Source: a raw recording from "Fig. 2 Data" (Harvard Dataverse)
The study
The paper concerns how long fluorescent proteins take to mature in living cells. In this experiment, bacteria (E. coli, inferred) of three strains share one agarose microfluidic chip: mut1 and mut2 (inferred GFPmut1 and GFPmut2) and MG (inferred MG1655 parent without GFP, an autofluorescence control).

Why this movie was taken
It is one of 20 tracks cropped by the authors from 5 fields, collected so that strains can be compared under shared conditions. This is mut1, field 5, track 6; the promoter is not recorded. The track is 100 µm long and 1.2 µm deep, with flow gutters at its ends (inferred). M9-based medium, 34.5 °C (unit inferred), 40x objective. Top panel: phase contrast (cells dark). Bottom: same place and time, GFP channel (brighter means more signal, including autofluorescence). 300 frames, every 3 min (minutes inferred), 0 to 897 min; 0.099 µm per pixel. No stimulus or medium switch is recorded. Fluorescence is smoothed and background-subtracted; contrast is fixed, without bleaching correction. Uneven glow can remain, and loose cells outside the track may be another strain.

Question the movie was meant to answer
How do growth, division and GFP-channel brightness of cells in the track behave over time, and how does brightness compare between cells?

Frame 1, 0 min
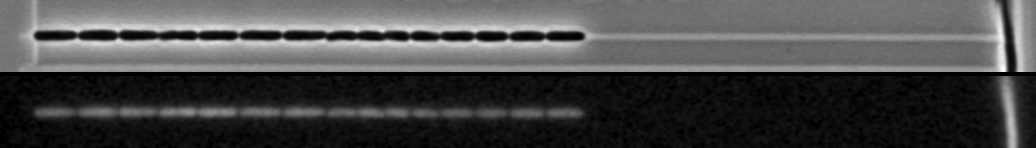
The system is a clonal-looking file of rod-shaped bacteria, probably E. coli carrying GFPmut1, held in an agarose track about one cell wide. Nutrients reach the cells through the gel and from the gutters. Each rod lengthens along its axis, builds a septum at midcell and splits into two, so growth can only push neighbours along the track. GFP is made as a dark polypeptide that folds and then oxidises its chromophore before it glows. Since GFP is usually stable in E. coli, brightness in steady growth reflects synthesis and maturation balanced mainly against dilution by growth. With no switch recorded, the movie probes that balance and its cell-to-cell spread rather than maturation time directly.

At the start, about 14 cells fill roughly half the track, packed end to end from one end, leaving room to expand. Their lengths, about 3 to 4 µm, and narrow junctions fit an unsynchronised, dividing population, though one frame cannot show growth. All are modestly fluorescent, with a few nearer the packed end slightly brighter; some of the signal may be autofluorescence. A longer cell with no visible septum lies across the far end, brighter than the file. It is possibly a filament that has stopped dividing, and may belong to another strain.

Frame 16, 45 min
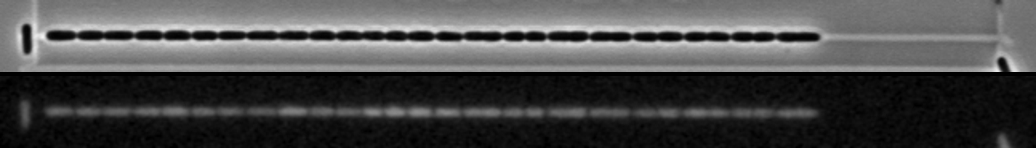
The file is in active growth: cells elongate and divide along its whole length, and because every cell adds length, the leading end advances faster as more growing cells push behind it. The file lengthens from about 54 to 76 µm, but that hides much of the growth, because cells also leave at the gutter end from the start. Every few minutes an outer cell slips out, the end lies 2 to 3 µm deeper in the track, and the gap refills. By 45 min the lineages of about five of the original 15 cells have gone. Inside the file, cell junctions separate about 2.3-fold in 45 min, a doubling time near 37 min. The file expands both ways from a near-stationary point about two-thirds of the way toward its leading end. Cell number rises from about 15 to 25-27 despite the losses, so many cells that began long have divided.

Typical brightness slips only slightly, so GFP synthesis and maturation probably nearly keep pace with dilution. The brighter cells near the packed end are expelled by about 37 min, while a slightly brighter group persists beside the stationary point, as expected if sisters inherit similar GFP pools.

The long bright cell is gone by 30 min, replaced by a shorter, much dimmer rod. Gutter flow probably exchanges these loose cells, so they are poor references for the file.

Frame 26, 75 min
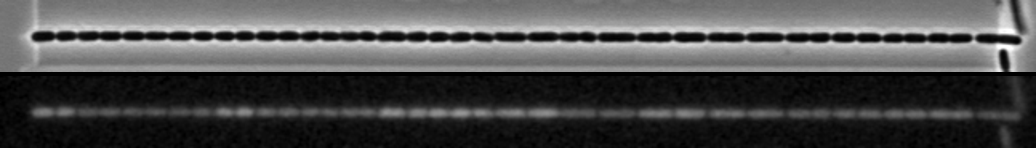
The file now fills the track and is becoming a continuous culture: growth everywhere inside is balanced by cells pushed out into the gutters. Until about 60 min the leading end still advances freely. By 66 min it reaches the far gutter, and by 75 min a cell projects into it. The file lengthens from 76 to about 95 µm, slowing late because cells now leave at both ends, not because growth stops. At the originally packed end, two dim cells seen beyond a bright sister pair at 69 min are gone by 75 min, leaving that pair outermost.

Recognisable cells move apart about 1.6-fold in 30 min, a doubling time near 42 min for the whole file, slightly slower than before. The packed-end half may grow a little more slowly than the far half.

One brighter cell near the packed end at 60 min has become two similarly bright daughters by 66 min, supporting inheritance of GFP pools. Division splits cytoplasm and GFP together, so concentration is preserved. Overall brightness stays level, and cells near the gutters look neither consistently brighter nor dimmer.

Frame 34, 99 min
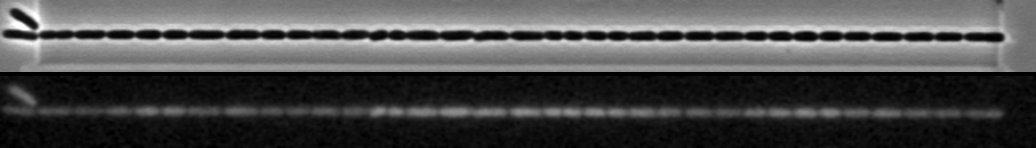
The file now works as a space-limited culture: every cell keeps elongating, and the surplus is pushed out at both ends. Recognisable bright lineages separate by about 1.44-fold in both halves of the track, giving a doubling time near 45 min, close to the last estimate, and suggesting that nutrients are not limiting mid-file.

The packed-end bright pair grows about as fast without dividing. More generally, cells become longer and fewer, roughly 40 falling to 35, so elongation and export outpace division, probably because many cells divided recently and together. Division does occur: one mid-file bright cell becomes two short sisters by 96 min.

Outer cells leave singly or in short groups, including the bright pair formerly outermost at the packed end. The file barely shifts near the mid-file bright group, so position alone should let those lineages outlast the outer ones. Their brightness stays level despite growth, so GFP production still appears to match dilution.

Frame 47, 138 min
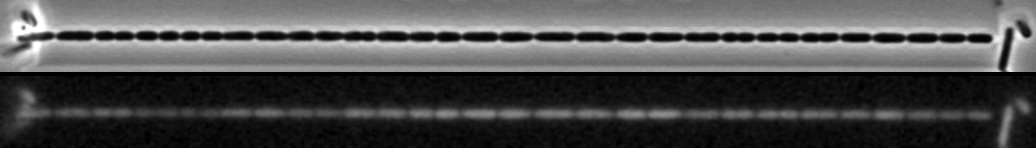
The file keeps renewing itself from the middle: cells grow throughout, so each is carried outward faster the farther it lies from the near-stationary point mid-file. Recognisable lineages separate about 1.95-fold in 39 min, a doubling time of roughly 40-41 min, so growth is steady or slightly faster than in the previous interval.

This drift sorts lineages by position. A bright group on the far side moves out to become outermost by 120 min, projects into the gutter at 126 min and is gone by 132 min, while the mid-file bright lineage stays and expands. A bright cell there divides between 111 and 120 min into two similarly bright daughters, which have both elongated by 138 min. Brightness thus persists through about one doubling, as expected if daughters inherit GFP and keep making it at similar rates.

At 138 min, long cells cluster mid-file and shorter ones in neighbouring stretches, probably because relatives still share cell-cycle phase. Gutter rods keep changing, and their origin is uncertain.

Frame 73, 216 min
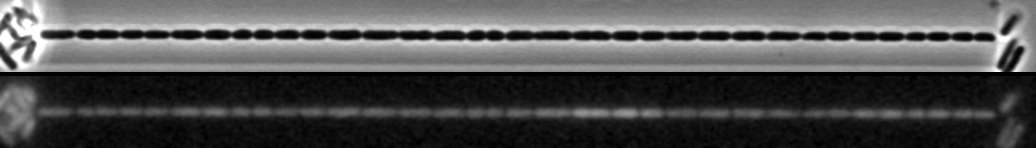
Growth still runs along the whole file, but the stationary point lies to the packed-end side of the bright mid-file lineage, so that lineage is now being carried outward. From 165 to 204 min the whole file stretches nearly twofold, a doubling time near 40 min. The stretch between the bright lineage and a second bright patch nearer the packed end expands about 1.8-fold, so the middle may grow slightly more slowly than the flanks. The bright far-side cells from 138 min near the gutter by 177 min and have probably left by about 189 min. Export is pulsed: outer cells protrude, as at 165 and 204 min, then detach.

The brightest branch of the mid-file lineage grows brighter until about 190 min while its cells lengthen and divide, so GFP synthesis and maturation there probably exceed dilution. Between 189 and 204 min the longer of two bright sister-like cells divides while its neighbour elongates. The trio stays brighter than most of the file after more than one doubling, when dilution alone should have halved any inherited excess. Higher GFP production therefore probably persists in this lineage, while the typical cell dims slightly.

Loose rods crowd the packed-end gutter, and their overlapping, defocused glow cannot be compared with the file.

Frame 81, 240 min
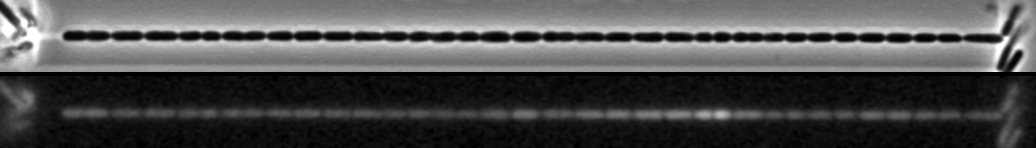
The file stays in steady exponential growth. The bright lineage separates from a modestly bright cell nearer the packed end about 1.5-fold in 24 min, and from bright far-side cells at a similar rate, giving a doubling time near 40 min, unchanged. Both flanks move outward from a stationary point just to the packed-end side of mid-file. The far-side bright cells leave by 237 min, and the packed-end cell, now nearly or fully divided, becomes outermost by 240 min after its outer neighbours detach.

GFP level now diverges. The typical cell dims by roughly 15% with no change in growth, so dilution has not quickened; lower GFP production in the lineages now filling the track is more likely. The brightest cell goes the other way: it divides between 231 and 237 min into two short sisters about a fifth brighter than their mother had been, while the neighbour on the gutter side fades slightly but stays well above the file's level. Dilution alone should have removed about a third of the mother's GFP concentration, so synthesis and maturation probably exceed dilution in this branch, though not in all relatives.

The packed-end gutter crowd thins around 225 min as flow exchanges loose cells, but it never clears.

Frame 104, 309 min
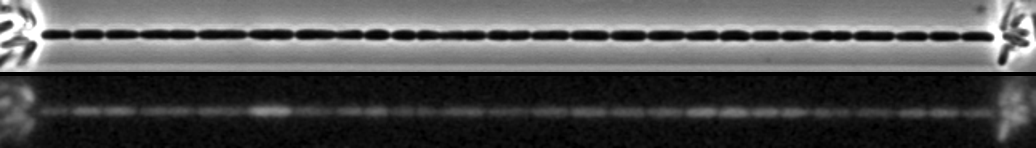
The file speeds up within this interval while its cell-to-cell differences turn over: export removes one bright branch as another cell brightens. The doubling time is still near 40 min at 240-255 min, but it shortens to about 36 min by 260-275 min and to about 31 min from 276 min onward. The change is seen along the whole track and has no recorded cause. The bright sisters elongate, fading slightly, and reach the far end at 276 min, but by 285 min they have been lost to the gutter. Their position, not any visible growth defect, explains the loss.

A modestly bright mid-file cell becomes two cells by 276-285 min and apparently four by 309 min. All stay slightly brighter than many others and hold nearly the same brightness over more than three-fold growth, so above-average GFP production probably persists here too.

On the packed-end side, a cell modest at 285 min brightens by 297 min and is the brightest in the file at 309 min, at nearly twice its earlier intensity. It lengthens by more than half over the same 24 min, so slower dilution is unlikely; more GFP is probably being made or maturing.

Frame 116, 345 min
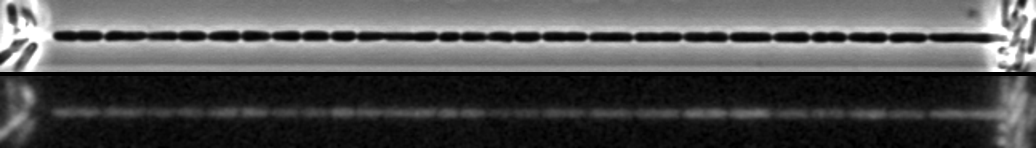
The file keeps the faster growth it has just reached. The brightest cell and the bright far-side lineage separate about 1.95-fold between 309 and 339 min, and a modest cell between them gives nearly the same expansion. The doubling time is therefore near 31 min. The stationary point stays just to the packed-end side of mid-file, so growth is fast along the whole track. No recorded change explains it.

The brightest cell divides around 315-321 min. Its daughters together nearly double in length by 339 min and remain the brightest in the file: they brighten a little until about 324 min and then fade only modestly, so they probably still make and mature GFP at a high rate. By 345 min both have been lost to the gutter.

Most of the far-side bright group has left too. The brightest pair remaining descends from a modest cell that divides by about 327 min and brightens by about a third as it grows. Brightness along the file is now more even: export has removed the bright outlier while GFP production elsewhere keeps pace with dilution.

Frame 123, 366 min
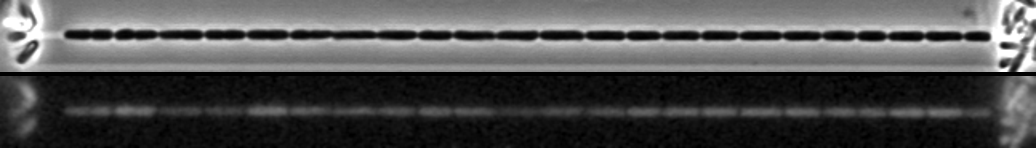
The file keeps up its faster growth, so the speed-up was not a brief burst. A bright packed-end pair and the brightest far-side cell move apart about 1.6-fold in 21 min, giving a doubling time of 30-32 min. The stationary point remains just to the packed-end side of mid-file. Export is still pulsed: a long cell at the far end slides into the gutter by 351 min, and small groups leave the packed end, whose gaps refill within minutes.

The bright far-side cell divides by about 354 min, and its daughters stay slightly brighter than most while its bright neighbour's branch appears closer to the file's level. On the packed-end side, the bright pair lengthens roughly 1.5-fold and becomes outermost, with midcell constrictions. Its inner member and another cell farther inward brighten by about a quarter to a third, although dilution alone should have removed about a third of their GFP concentration. GFP synthesis and maturation therefore probably exceed dilution in these cells despite rapid growth, with differences persisting between branches.

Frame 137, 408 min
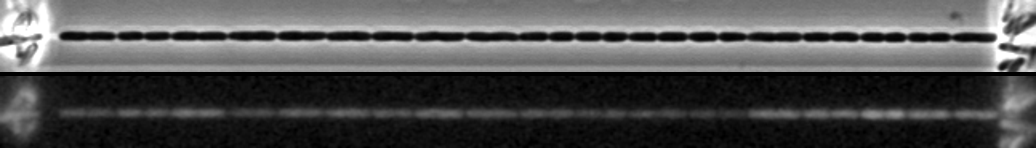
The file keeps growing at the faster rate, and its division cycles are now clearly bunched. Cells shorten together as a wave of divisions raises their number from about 24 to over 30 by 381 min. They then elongate while export thins the file to about 23 by 402 min, and a second round is under way by 408 min. That spacing, roughly 30 min, matches the 31-33 min doubling time from separating bright lineages. Relatives probably still share cell-cycle phase.

The bright packed-end cell divides by 372 min; both daughters are outermost at 393 min and have left the track by 402 min.

A modest far-side cell divides by about 381 min. Its inner daughter brightens by about a third to become the brightest in the file and divides again by 408 min, while its sister ends dimmer. The stretch next to them toward mid-file, close to the file's level at first, also brightens from about 384 min, by roughly 1.7-fold, while elongating. The lineage farther inward stays dim through more than one doubling. Neighbours share medium and growth rate, so differences in GFP production between lineages are more likely than local conditions.

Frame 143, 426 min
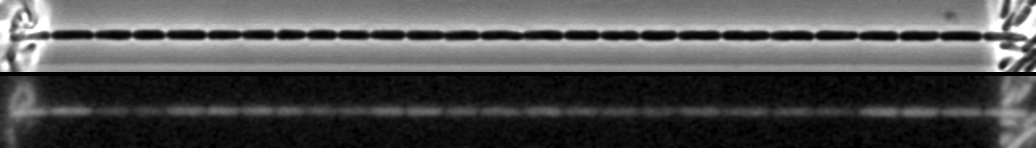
The division wave that was starting at 408 min runs to completion, and the file then returns to elongation and export. Long cells on the packed-end side and mid-file split by about 414-417 min, roughly 33 min after the previous wave, so relatives stay loosely in phase. Afterwards cells lengthen from about 2.5-3 to 3.5-4 µm while their number falls from just over 30 to about 25. A bright packed-end pair and the far-side bright group separate about 1.47-fold in 18 min, a doubling time near 32 min, so growth is steady.

The brightest far-side sisters are pushed out one after the other, by 420 and 423 min, the inner one still bright. The packed-end pair becomes outermost, and one member enters the gutter by 426 min.

Inside, a mid-file bright cell yields two similarly bright daughters, and a dim cell beside the bright packed-end pair yields two dim ones. Such sharp borders between neighbours fit inherited differences in GFP production, though inherited pools also contribute over this short interval.

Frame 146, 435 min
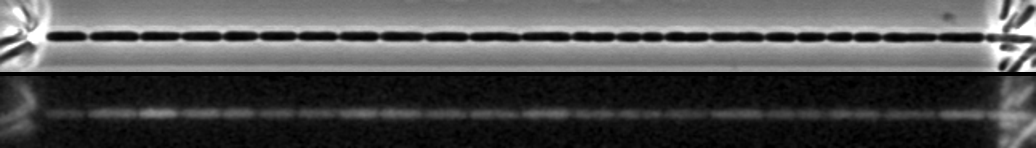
The file keeps growing quickly, but its division timing is now regional rather than shared. In the stretch just far-side of mid-file, about five neighbouring cells constrict and split between 429 and 435 min, while packed-end cells mostly elongate, from roughly 3 to 3.5-4 µm. The file-wide wave of divisions seen earlier has drifted apart into staggered local clusters, probably of relatives. The new sisters resemble each other in brightness, as expected when cytoplasmic GFP is partitioned.

Bright cells on both flanks move away from a bright mid-file cell about 1.2-fold in 9 min, a doubling time near 30 min. That cell lengthens by about a quarter almost in place, so the stationary point now lies close to it.

Export removes the remaining bright packed-end cell by 432 min and the outer dim cell behind it by 435 min. Third from the packed end, inside another dim cell and a moderate one, a cell progressively becomes the file's brightest while elongating about 20%. Its GFP synthesis or maturation probably exceeds dilution; its neighbours do not brighten similarly, so a local imaging change is less likely.

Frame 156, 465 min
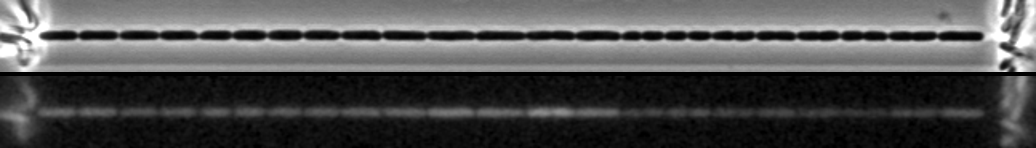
The file keeps growing at about 33 min per doubling: its cells move about 1.9-fold apart in 30 min, slightly slower than before. The stationary point now lies at the packed-end edge of the mid-file bright cell. That cell divides by about 444 min, and both daughters then elongate about 1.6-fold.

The regional division timing continues. Many packed-end cells split between 441 and 450 min and then elongate, while the stretch just far-side of mid-file splits again around 456-465 min, about one doubling after its previous cluster.

The former brightest cell, elongating to about 4.5 µm, becomes outermost at 444 min and is gone by 450 min, so export again removes an outlier before its descendants can spread. Mid-file, the packed-end daughter brightens by about half to become the brightest in the file and is constricting by 465 min, while its sister holds its level and the neighbouring far-side lineage stays dim. From about 450 min a cell a few positions toward the packed end brightens by a similar fraction. GFP synthesis or maturation probably exceeds dilution in these cells, perhaps through random expression differences that arose after division.

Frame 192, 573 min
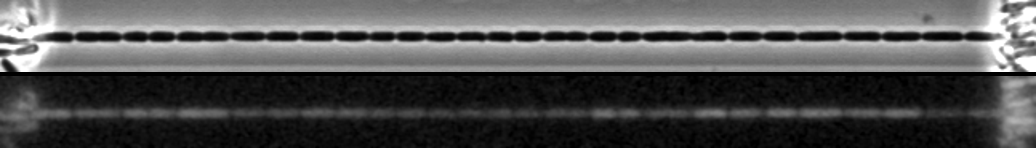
The file keeps growing exponentially, and position decides whose descendants inherit the track. A single long, modestly fluorescent cell sat near the stationary point at 465 min. It divides by 483 min, and by 573 min its lineage, followed by position between two brighter groups, is about 15 cells filling nearly half the track. Those groups' inner borders separate about 4.6-fold between 501 and 573 min, a doubling time of 32-33 min.

The dim far-side lineage, still present at 519 min, is expelled by 537 min. Most of the bright packed-end branch has left by 573 min.

By 501 min the dimmer mid-file sister's descendants roughly match those of its brighter sister, so the difference I noted at 465 min was transient. Their outer relatives fade toward the file's level by 555 min, while a modest cell in the expanded lineage brightens and becomes a pair by 573 min. GFP production probably fluctuates over a few generations, outlasting single divisions without being permanently inherited.

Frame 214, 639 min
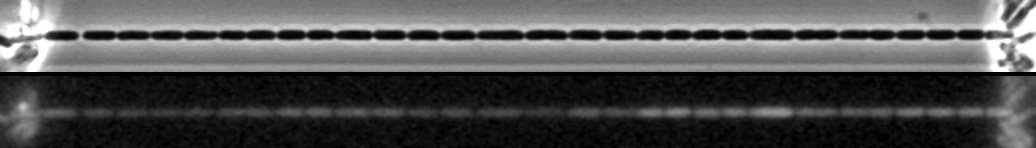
The file keeps growing exponentially, and the near-stationary point now lies somewhat to the far side of mid-file, so a different lineage is favoured. The bright pair there expands about fourfold in 66 min, from roughly 5 to 20 µm, while its inner edge drifts only about 5 µm. That gives a doubling time of 32-33 min, as before, and dimmer lineages on its packed-end side separate from it at the same rate. The previous bright branch at the packed end is gone by 594 min, and the older far-side bright cells have left by 639 min.

By 639 min the pair has about six descendants, still brighter than their inner neighbours, although dilution alone should have cut inherited GFP to a quarter. Enhanced production therefore probably lasts at least two doublings here. Within the lineage, a cell divides around 606-618 min; its inner daughter lengthens about 1.6-fold yet becomes the file's brightest, while its sister stays modest. Shared growth conditions suggest that fluctuating GFP synthesis is layered on this longer-lived difference.

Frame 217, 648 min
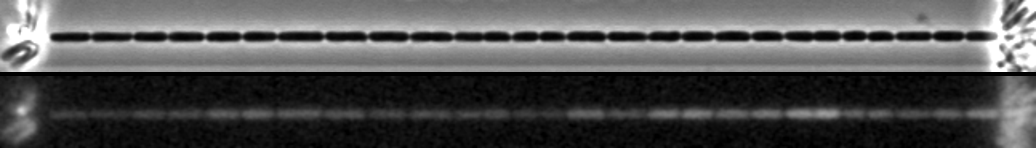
The file stays in steady exponential growth, while new cells are outnumbered by those expelled. A bright packed-end group and the brightest far-side cell move apart about 1.2-fold in 9 min, again a doubling time near 32 min. About three cells leave each end while three divide in this interval, so the file thins from about 30 to 27 cells.

The brightest cell lengthens from about 4 to 5 µm and divides by 648 min into two similarly bright daughters. Dilution alone should have removed nearly a fifth of its GFP concentration, yet no clear fading is visible, so synthesis and maturation probably still keep pace.

The stationary point now lies at the packed-end edge of a moderately bright cell, which elongates about 1.2-fold nearly in place. Beside it, two long dim cells divide into four dim daughters. The bright cell stays sharply distinct from dim neighbours on both sides despite shared growth conditions, consistent with cell-specific GFP production. Its position now favours its descendants, whatever their brightness.

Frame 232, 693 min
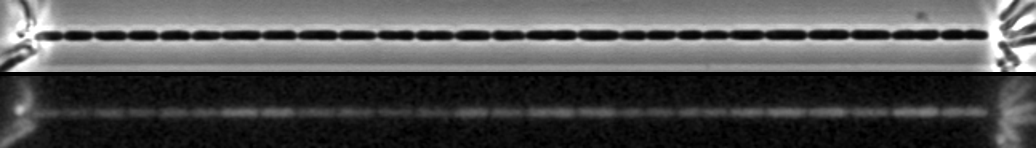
The file stays at steady exponential growth, and its bright lineages are replaced by export while new ones emerge. The packed-end group and the bright far-side pair separate about 1.4-fold by 663 min, a doubling time near 31 min, as before. By 678 min that packed-end group has left; by 684 min both far-side sisters have too, the outer one first.

The moderately bright central cell divides by 663 min. Its daughters together reach roughly 2.4 times its original length, but stay almost in place as the stationary point shifts to their far-side edge. They fade yet remain above several dim neighbours, so GFP production probably offsets much of the dilution.

Brightness also arises afresh. The dim packed-side neighbour divides by about 684 min, and its outer daughter becomes brighter than its sister. Farther out, a modest cell gives two daughters that are among the brightest by 693 min. Because these cells are still growing, fluctuating GFP synthesis or maturation is more likely than slower dilution.

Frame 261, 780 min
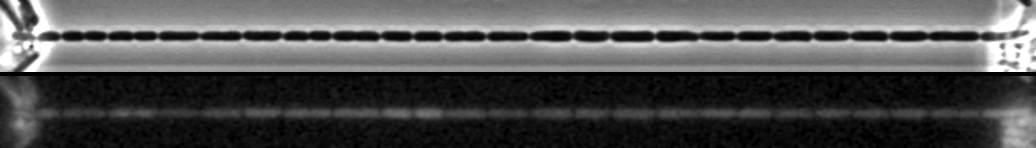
The file keeps growing exponentially, and the packed-side daughter of the central cell now takes over much of the track because it starts beside the stationary point. That cell, about 5 µm long and constricted at 693 min, divides by 708 min; by 780 min its lineage is about nine cells spanning 33 µm, a third of the file. The roughly 6.4-fold expansion gives a doubling time near 33 min, with growth along the whole file slowing slightly, to about 35-36 min, around 735-755 min. Its far-side edge drifts only about 5 µm.

Export clears the rest: the packed-end pair that was among the brightest at 693 min is gone by 723 min, and the far-side bright groups leave successively.

Within the expanding lineage, GFP rank changes. One branch is brightest at 723 min, then fades toward its relatives. The other is modest at 723 min, but one of its daughters is brightest by 750 min and divides by 765 min into a pair still brightest at 780 min. Since that branch more than doubled in length after 738 min, GFP synthesis and maturation probably keep pace with dilution there. Close relatives diverging again favours expression that fluctuates over about a generation or two.

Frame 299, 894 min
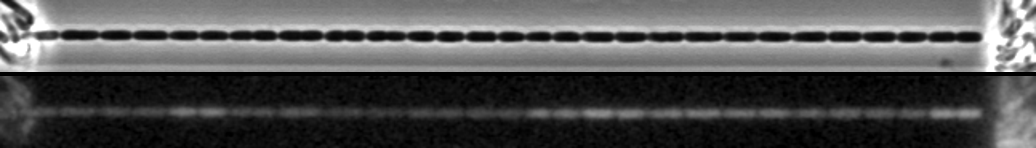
The file keeps growing exponentially, but the lineage that was taking over at 780 min loses its advantage because the stationary point now lies to its far side. Its brightest pair is carried toward the packed-end gutter and is gone by 837 min, so that takeover was temporary.

A modest cell near the new stationary point divides by 798 min. Its inner daughter gives a pair by 819 min, four cells by 855 min and about eight by 894 min. Their stretch grows from roughly 5 to 16.5 µm between 819 and 876 min, a doubling time near 32 min.

That pair brightens until 837 min despite lengthening about 1.45-fold, so GFP synthesis or maturation probably exceeds dilution. Its descendants then fade, but far less than the more than threefold drop expected from dilution alone. The other daughter's branch stays dimmer at first, yet probably produces the bright far-end pair at 894 min. The dim packed-side neighbours stay dim for over two doublings, so expression differences persist for a few generations without being fixed.

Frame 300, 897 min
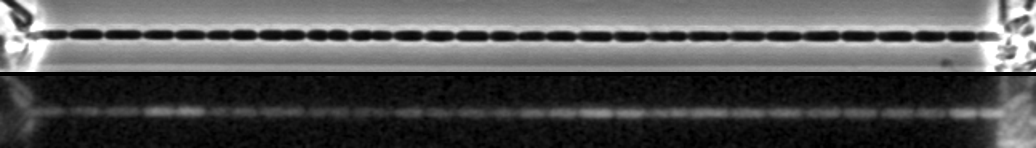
The file ends the movie still in steady exponential growth, with export balancing it at the track mouths. The bright packed-end pair and the bright far-end pair each move about 2 µm outward in 3 min, so the stretch between them expands about 5-6%. That fits a doubling time in the 30s of minutes, too short an interval to distinguish from the earlier 32-33 min. The central bright pair hardly moves, placing the stationary point beside it. The outermost packed-end cell has left and its inner neighbour now protrudes into the gutter, while the outer bright far-end cell is entering the other one.

Brightness ranks do not visibly change, as expected when dilution removes only about 6%. Over the whole movie, the doubling time ran near 37 min at first, lengthened to 40-45 min, shortened to about 31 min between 255 and 285 min and then stayed within about 31-36 min. GFP differences lasted a few generations, and new bright branches kept arising. That fits fluctuating GFP production, although this steady-state record cannot separate synthesis from maturation.

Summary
The track works as a one-dimensional continuous culture. Rods, probably E. coli carrying GFPmut1, elongate and divide along its whole length, and growth pushes the outermost cells into the gutters. About 15 cells fill half the track at 0 min. Cells leave the packed end from the start, and the file reaches the far gutter by 66 min, after which growth is balanced by pulsed export at both ends. Doubling time is about 37 min at 0-45 min, 40-45 min at 45-250 min, and falls to about 31 min between 255 and 285 min. It then stays within about 31-36 min.

Each cell moves outward faster the farther it lies from a near-stationary point, which itself wanders from about 40 to 60% of the track. Lineages beside it expand, as at 465-573 and 693-780 min, but later drift moves them toward export. GFP is shared at division, so sisters usually start alike. Bright branches arise, last a few generations, then fade or leave, so GFP production probably fluctuates around a balance with dilution.

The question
The movie answers this partly. Growth and division are clear: both continue along the track throughout. A division wave is nearly file-wide at about 372-384 min and then breaks into staggered local clusters (429-465 min). Brightness is fairly even at 0 min. At 216, 408, 639 and 897 min a few brighter cells or groups stand out against dimmer neighbours, and their positions and lineages change. The typical cell dims by about a third, mostly between about 195 and 255 min. Most of that comes before growth quickens, so faster dilution cannot be the main cause. Two other mut1 tracks also dim and later recover much of their brightness, so simple cumulative bleaching is unlikely too.

Two no-GFP tracks on the chip read about 5-7 counts, against a typical 21-36 here, so roughly a fifth to a quarter of the signal is autofluorescence. One mut2 track starts brighter than three mut1 tracks but later overlaps them, so these records do not settle a strain difference. With no switch, maturation cannot be separated from synthesis.

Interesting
1. Growth speeds up without a recorded trigger, from about 40 to 31 min per doubling at 255-285 min. I am sure of the change, not its cause. Another mut1 track in the same field speeds up at about the same time, but a third one there and the tracks from other fields do not, which argues against a chip-wide temperature shift. Because growth began near 37 min and slowed first, slow adaptation is also a poor fit. A local change in medium supply is my guess; measuring gutter flow beside each track would test it.

2. Brightness differences outlast dilution. The group at 639 min is brighter than at 573 min after a fourfold expansion, and close relatives diverge at 693-780 min. Heritable but fluctuating expression, perhaps through plasmid copy number if GFP is plasmid-borne, is likely. Lineage autocorrelation with a second reporter, and chromosomal versus plasmid GFP, would test this.

3. Position appears to decide which lineages persist: bright and dim branches are both expelled. In models of open one-lane channels, lineages that start near the centre are likewise the most likely to take over (PMC10718426). Here the stationary point wanders near mid-track, but in a neighbouring track it stays close to one end for the whole record, so flow, friction or uneven export probably sets it. I am moderately sure. Simulating the track from measured growth rates, and repeating with changed gutter flow, would test it.

